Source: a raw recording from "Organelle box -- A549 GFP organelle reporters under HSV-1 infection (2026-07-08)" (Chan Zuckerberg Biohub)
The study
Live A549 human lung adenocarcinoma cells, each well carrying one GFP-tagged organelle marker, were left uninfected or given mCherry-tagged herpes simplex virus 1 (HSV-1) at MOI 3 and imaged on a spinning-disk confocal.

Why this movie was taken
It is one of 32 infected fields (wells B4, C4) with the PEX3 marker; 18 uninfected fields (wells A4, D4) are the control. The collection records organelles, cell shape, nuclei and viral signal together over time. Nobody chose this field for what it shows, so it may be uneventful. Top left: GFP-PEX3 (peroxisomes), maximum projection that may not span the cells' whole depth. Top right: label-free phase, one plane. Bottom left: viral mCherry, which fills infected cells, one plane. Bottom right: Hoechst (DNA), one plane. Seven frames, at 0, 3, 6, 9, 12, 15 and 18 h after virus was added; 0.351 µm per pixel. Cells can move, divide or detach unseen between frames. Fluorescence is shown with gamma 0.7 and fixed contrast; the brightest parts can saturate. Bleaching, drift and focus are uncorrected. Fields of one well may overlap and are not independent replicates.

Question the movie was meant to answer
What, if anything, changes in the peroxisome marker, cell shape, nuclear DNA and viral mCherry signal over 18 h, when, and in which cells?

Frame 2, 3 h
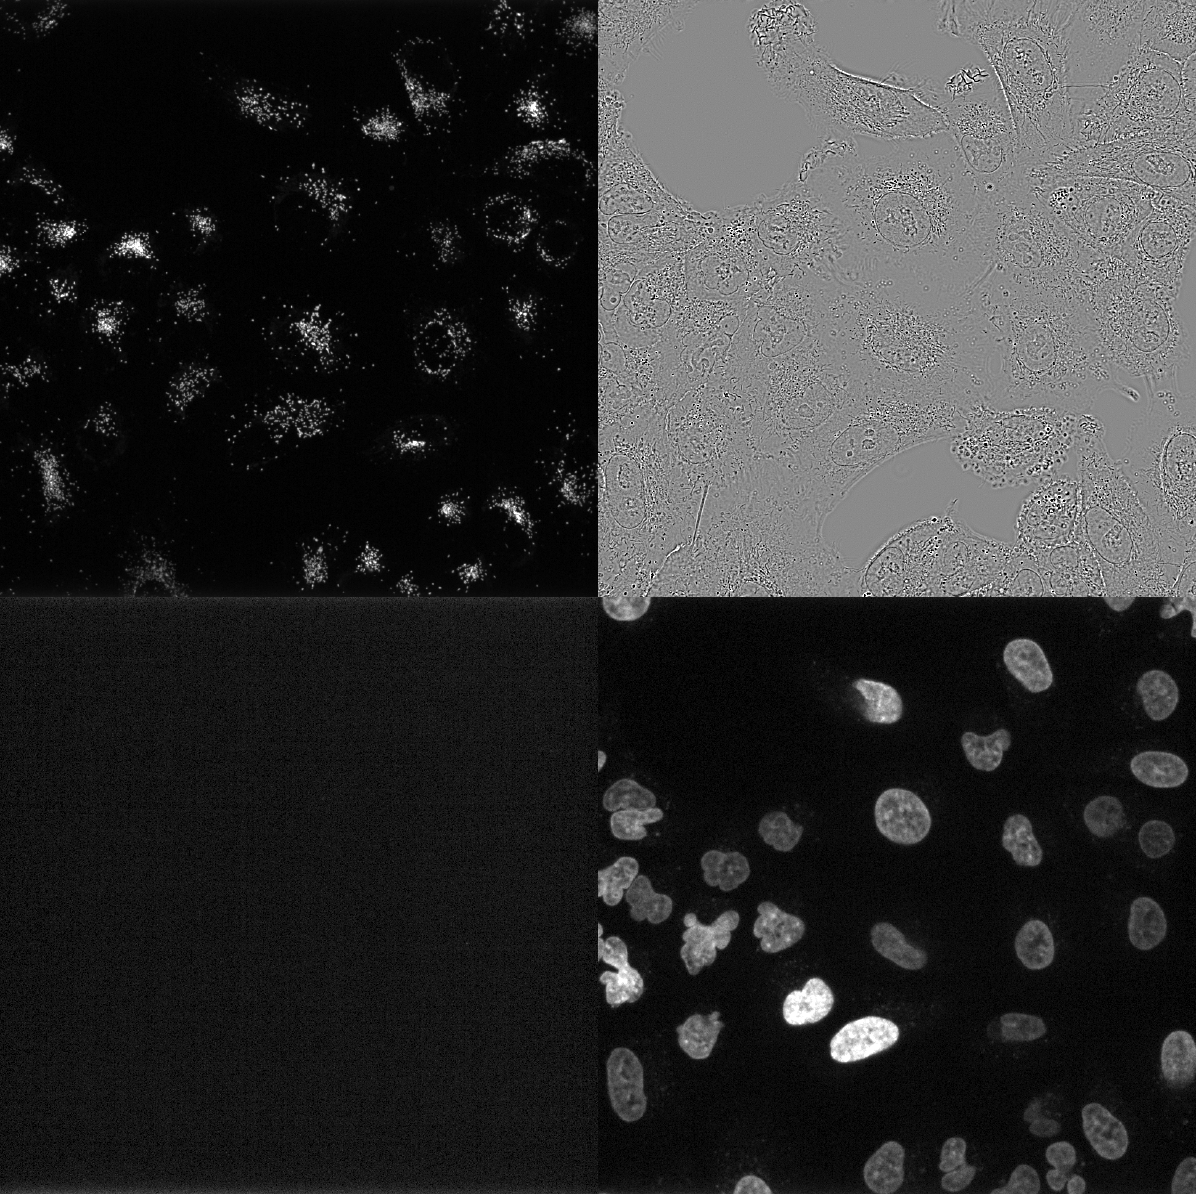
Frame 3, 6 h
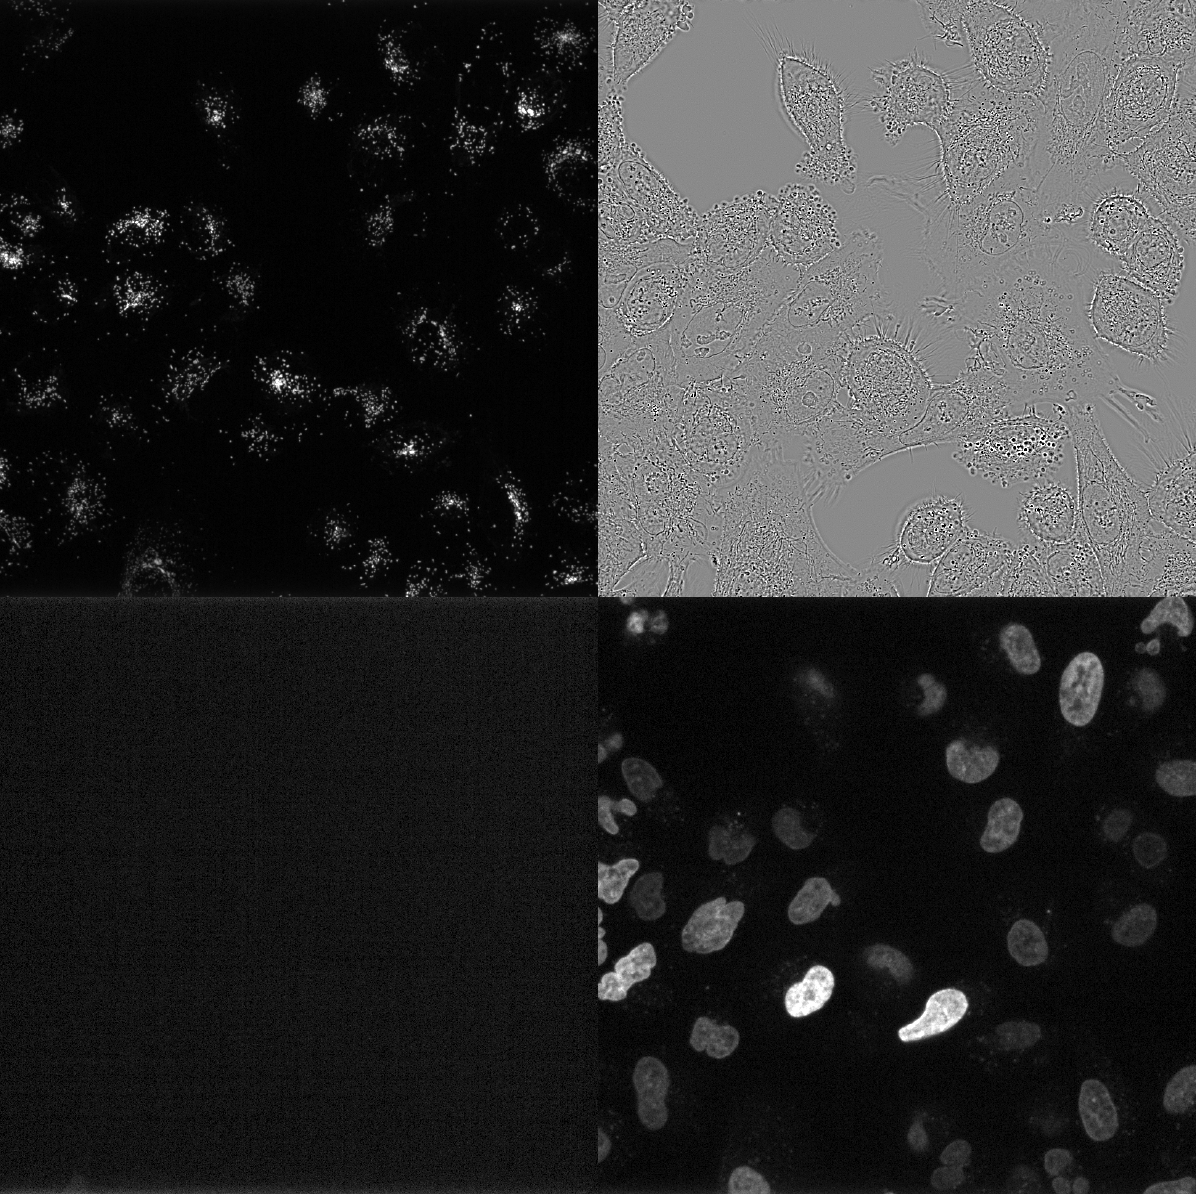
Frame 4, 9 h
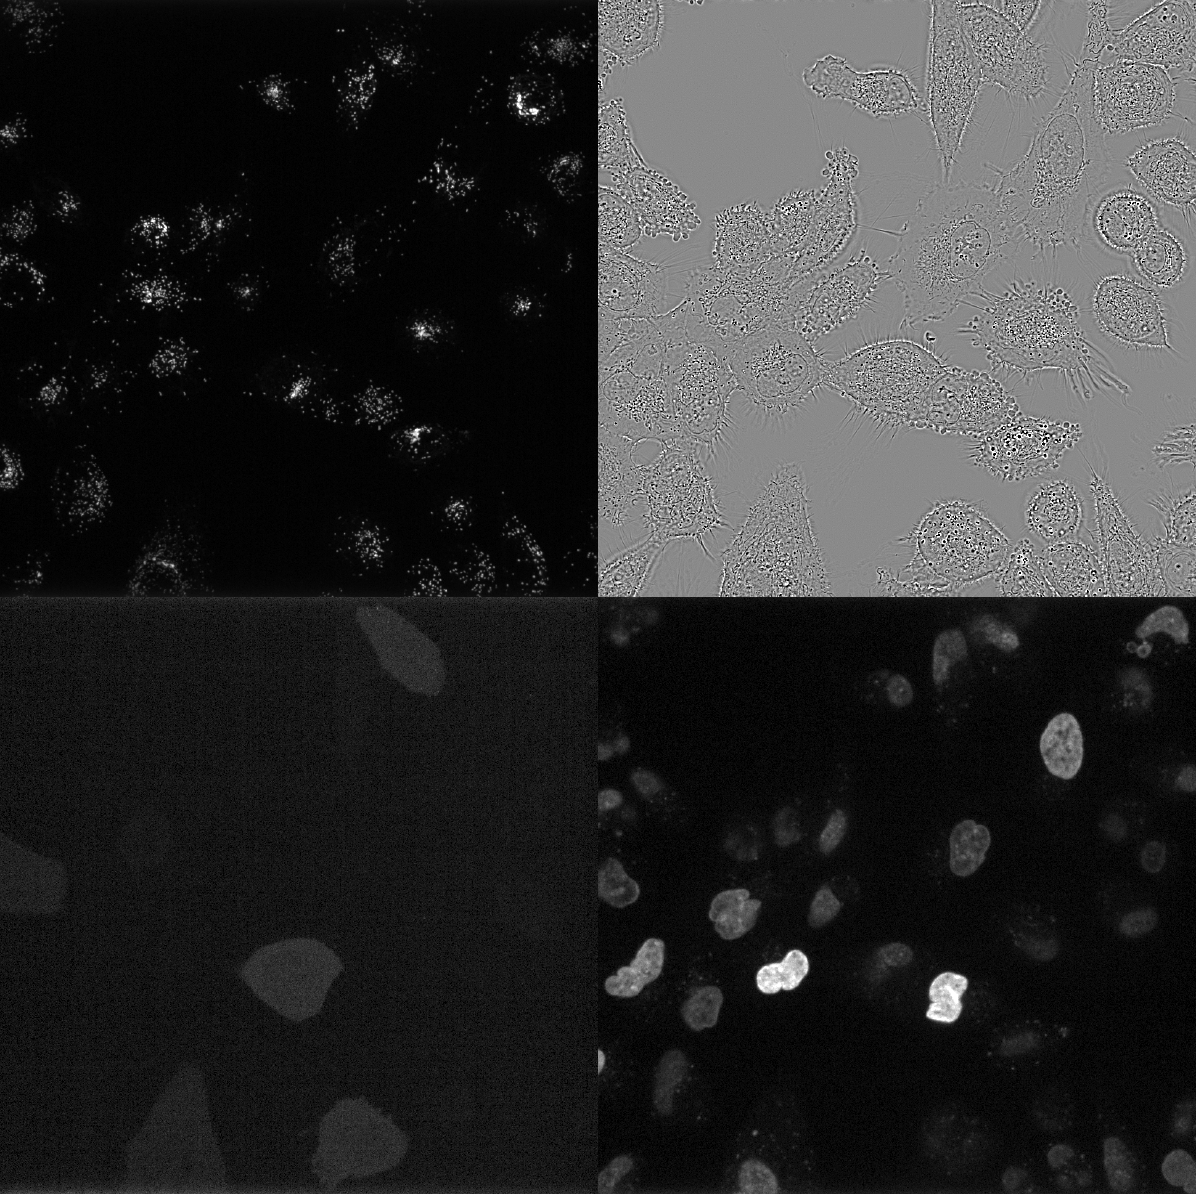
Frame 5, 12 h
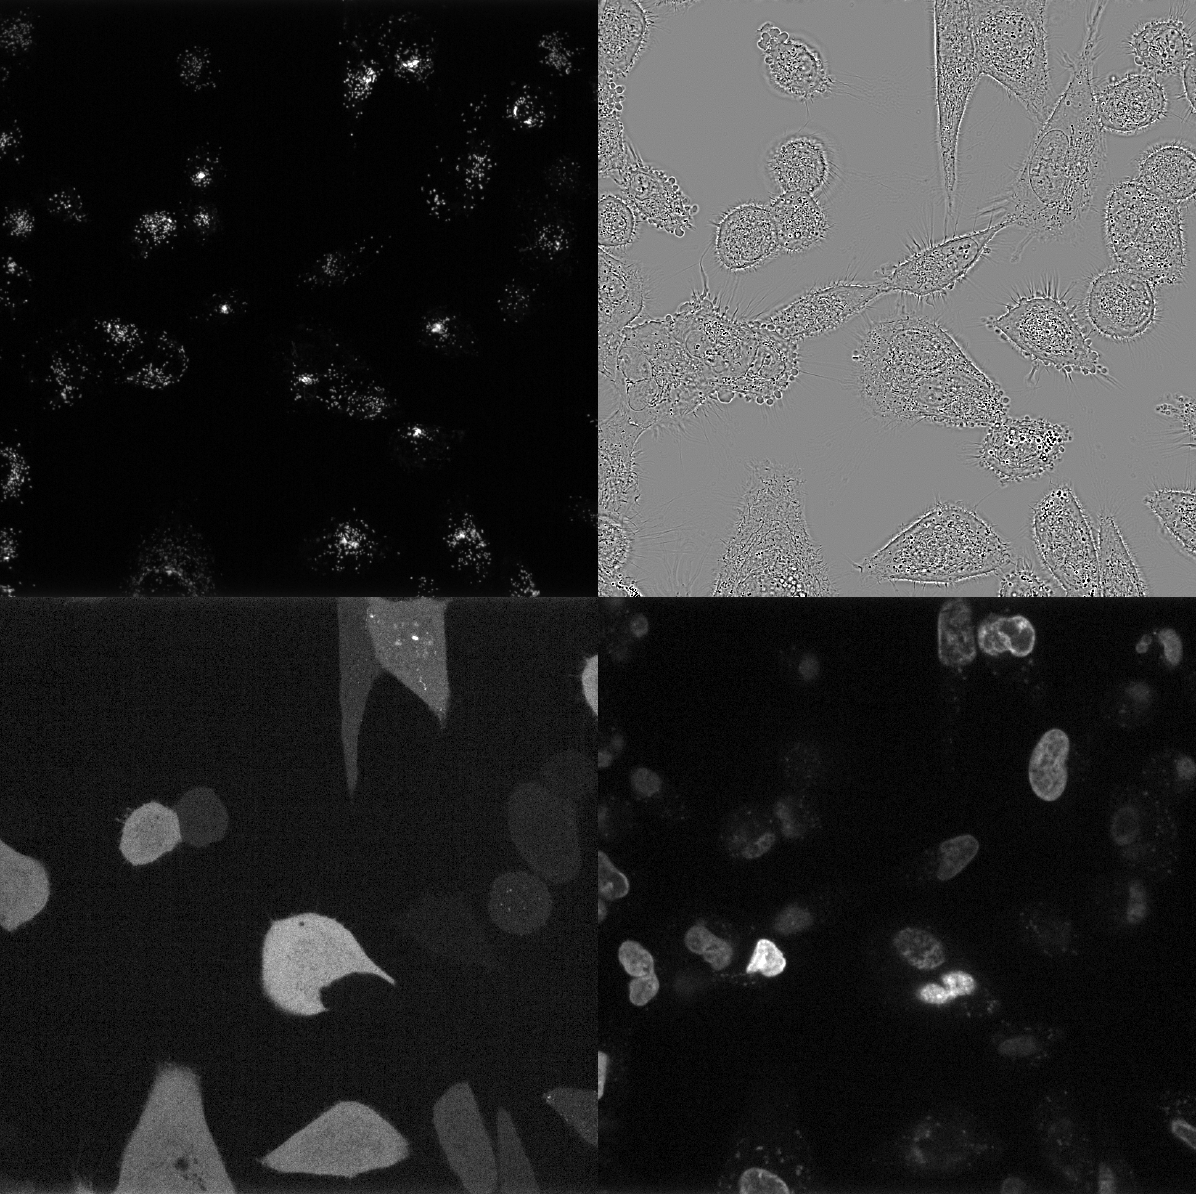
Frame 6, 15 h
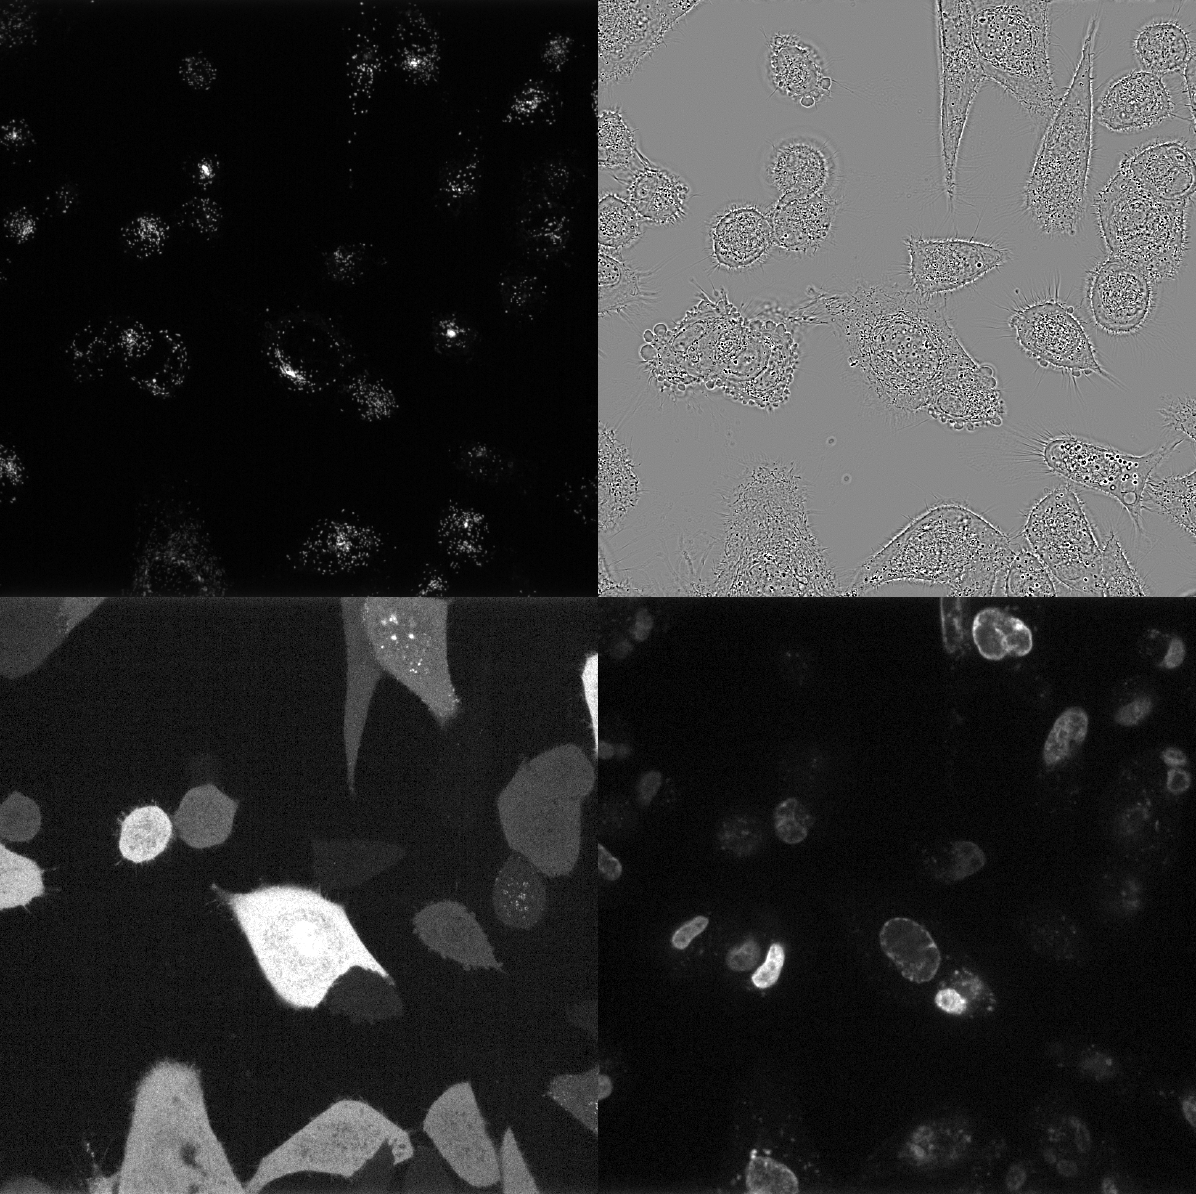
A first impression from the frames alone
Cells contract several hours before and partly independently of the viral reporter. Seen: at 6 h many cells have retracted onto fibres and some bleb while mCherry is at background; by 9 h only about five cells are clearly positive, yet contraction is widespread and open area has grown. Per the earlier notes, uninfected fields stay spread and other infected fields also open gaps. Known: HSV-1 rounds cells, and entering virions deliver tegument proteins before new viral proteins accumulate. Inference: the trigger is an incoming virion protein, an early viral gene, a paracrine signal or a component of the inoculum, not late viral expression. A reporter expressed or matured late could make this lead look longer than it is.

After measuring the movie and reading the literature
Cells contract before the herpes virus reporter glows
In three of three fields given herpes simplex virus, and in none of three uninfected fields, many lung cells had pulled in their edges by about 6 hours, before the virus's red reporter could be detected in all but a few of them; what triggers this was not tested.

What decides the cause is missing: no UV-inactivated virus, no virus-free inoculum and no early viral protein were imaged. What can be shown is the order of events.

In 3 of 3 infected fields (two wells), A549 cells contract before the reporter is detectable in all but a few; in 0 of 3 uninfected fields (two wells) do they. Cells flat at 0-3 h become compact by 6 h, with bright rims, retraction fibres or blebs. A texture/rim measure rises from 8-11% of the field at 0 h to 22-29% at 6 h, against 6-11% in uninfected fields, while mCherry covers 0.3, 0.4 and 5.6% of cell area. The rise is already present at 3 h. Net gap opening comes later, between 6 and 9 h; at 6 h open area is no larger than at 0 h in two of three fields. Uninfected gaps close.

Is contraction independent of infection? The evidence is mixed. Reporter-positive area at 9 h is the most contracted (44-48% strong texture), but reporter-negative area is also well above controls (26-35% against about 7-12%). Of 17 contracted cells hand-marked in B4_5 at 9 h, 10 were dark; 8 of those 10 exceeded control noise by 18 h, two weakly. That sounds like a lagging reporter, but flat dark area turns positive almost as often: textured against flat 0.62 v 0.60, 0.76 v 0.78 and 0.77 v 0.64 by 18 h. So contraction hardly predicts later reporter. Since most cells turn red and cells move, this test is weak in either direction.

Infection of the contracting cells themselves remains most likely (about 0.65, inference): MOI 3 should reach about 95% of cells, and early HSV-1 cytoskeletal change is known. A medium-borne or neighbour signal is not excluded (about 0.25). The first reader's claim that late expression is ruled out is too strong: the record does not say what drives the mCherry, and maturation and detection limits would delay it.

Excerpting matters. Phase and mCherry are single planes, so weak or out-of-plane mCherry can be missed and focus can alter texture; 8-bit display limits faint signal. None of this makes fibres, blebs and gaps in infected wells only. The GFP projection was not used.

The nearest paper, PMC7948757, staged fibre changes before gC-mCherry and rounding as it appears. What is left as new is modest: label-free contraction ahead of this reporter in A549, from two infected wells, with unblinded marking, 3 h sampling and cause untested.

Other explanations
1. A signal from neighbours, or something in the inoculum, contracts cells whether or not they express virus (about 0.25). For: field-wide texture rise by 3 h; contraction barely predicts later reporter in C4_5 and B4_5 by 18 h; some rounded cells stay dark; controls are 'uninfected', with no statement that they got virus-free inoculum. Against: positive areas are the more contracted, and gaps keep growing to 12-15 h instead of closing. Because most cells turn red by 18 h, the fate test has little power to separate this from the main explanation.
2. Virion proteins without new viral expression: a version of the main explanation, not separable here. It fits a 3 h onset; no test available.
3. Focus, well position, handling or the one-plane excerpt (about 0.07). For: phase and mCherry are single planes, controls are other wells, and texture can change with focus. Against: retraction fibres, blebs and gaps are real shape changes in both infected wells, and 0 h texture values overlap controls.
4. Mitotic rounding or cells stressed from the start (about 0.03 for the whole effect). Explains single cells (A4_4 at 9 h; the vacuolated cell present at 0 h), not a field-wide rise.

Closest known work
Nearest: PMC7948757 (opened, passages). HSV-1 with eYFP-ICP0 and gC-mCherry, HFF cells, MOI 3. Stress-fibre changes seem to start at stage 2 (ICP0 leaving the nucleus, before gC-mCherry); rounding starts at stage 3 as gC-mCherry appears; blebbing and thin protrusions at stage 4. Same: shape change tied to infection stage, a lagging late reporter, strong cell-to-cell variation. Different: rounding there coincides with the reporter, in fibroblasts. Captions to Figs 1 and 2 suggest they show this staging; figures not seen. Left as new: label-free contraction of A549 cells in 3 fields before this reporter, and the weak link between contraction and later reporter.
PMC5671993 (opened, passages): mCherry onset differs by more than 3 h between cells; late reporters later and noisier. No contraction in the passages read.
PMC8500954 (opened, passages): HSV-1 raises active RhoA, stress fibres and contractile activity in trabecular meshwork cells; no reporter timing.
PMC13431605 (opened, passages): F-actin rises at 6 hpi, falls at 12 and 24 hpi; US3 a key regulator. No shape-to-reporter order in the passages read.
PMC10385634 (opened, passages): ICP4-linked Rap1b activation and cytoskeletal rearrangement; candidate route only.
PMC5676043 (opened, passages): single-cell reporter tracking with cell shape as predictor; contraction before reporter not reported in the passages read.

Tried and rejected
Open area alone: hardly changes by 6 h because earlier spreading offsets it. mCherry contour without flat-field correction: too noisy, replaced using control frames. Hoechst per nucleus as an infection mark: dims in controls too and nuclei leave the plane. My first reading that 8 of 10 dark contracted cells turning positive shows the reporter simply lags in infected cells: withdrawn as a discriminating test, because flat areas turn positive almost as often. A precise lead time: 3 h sampling gives only about 3-6 h in most hand-tracked cells.

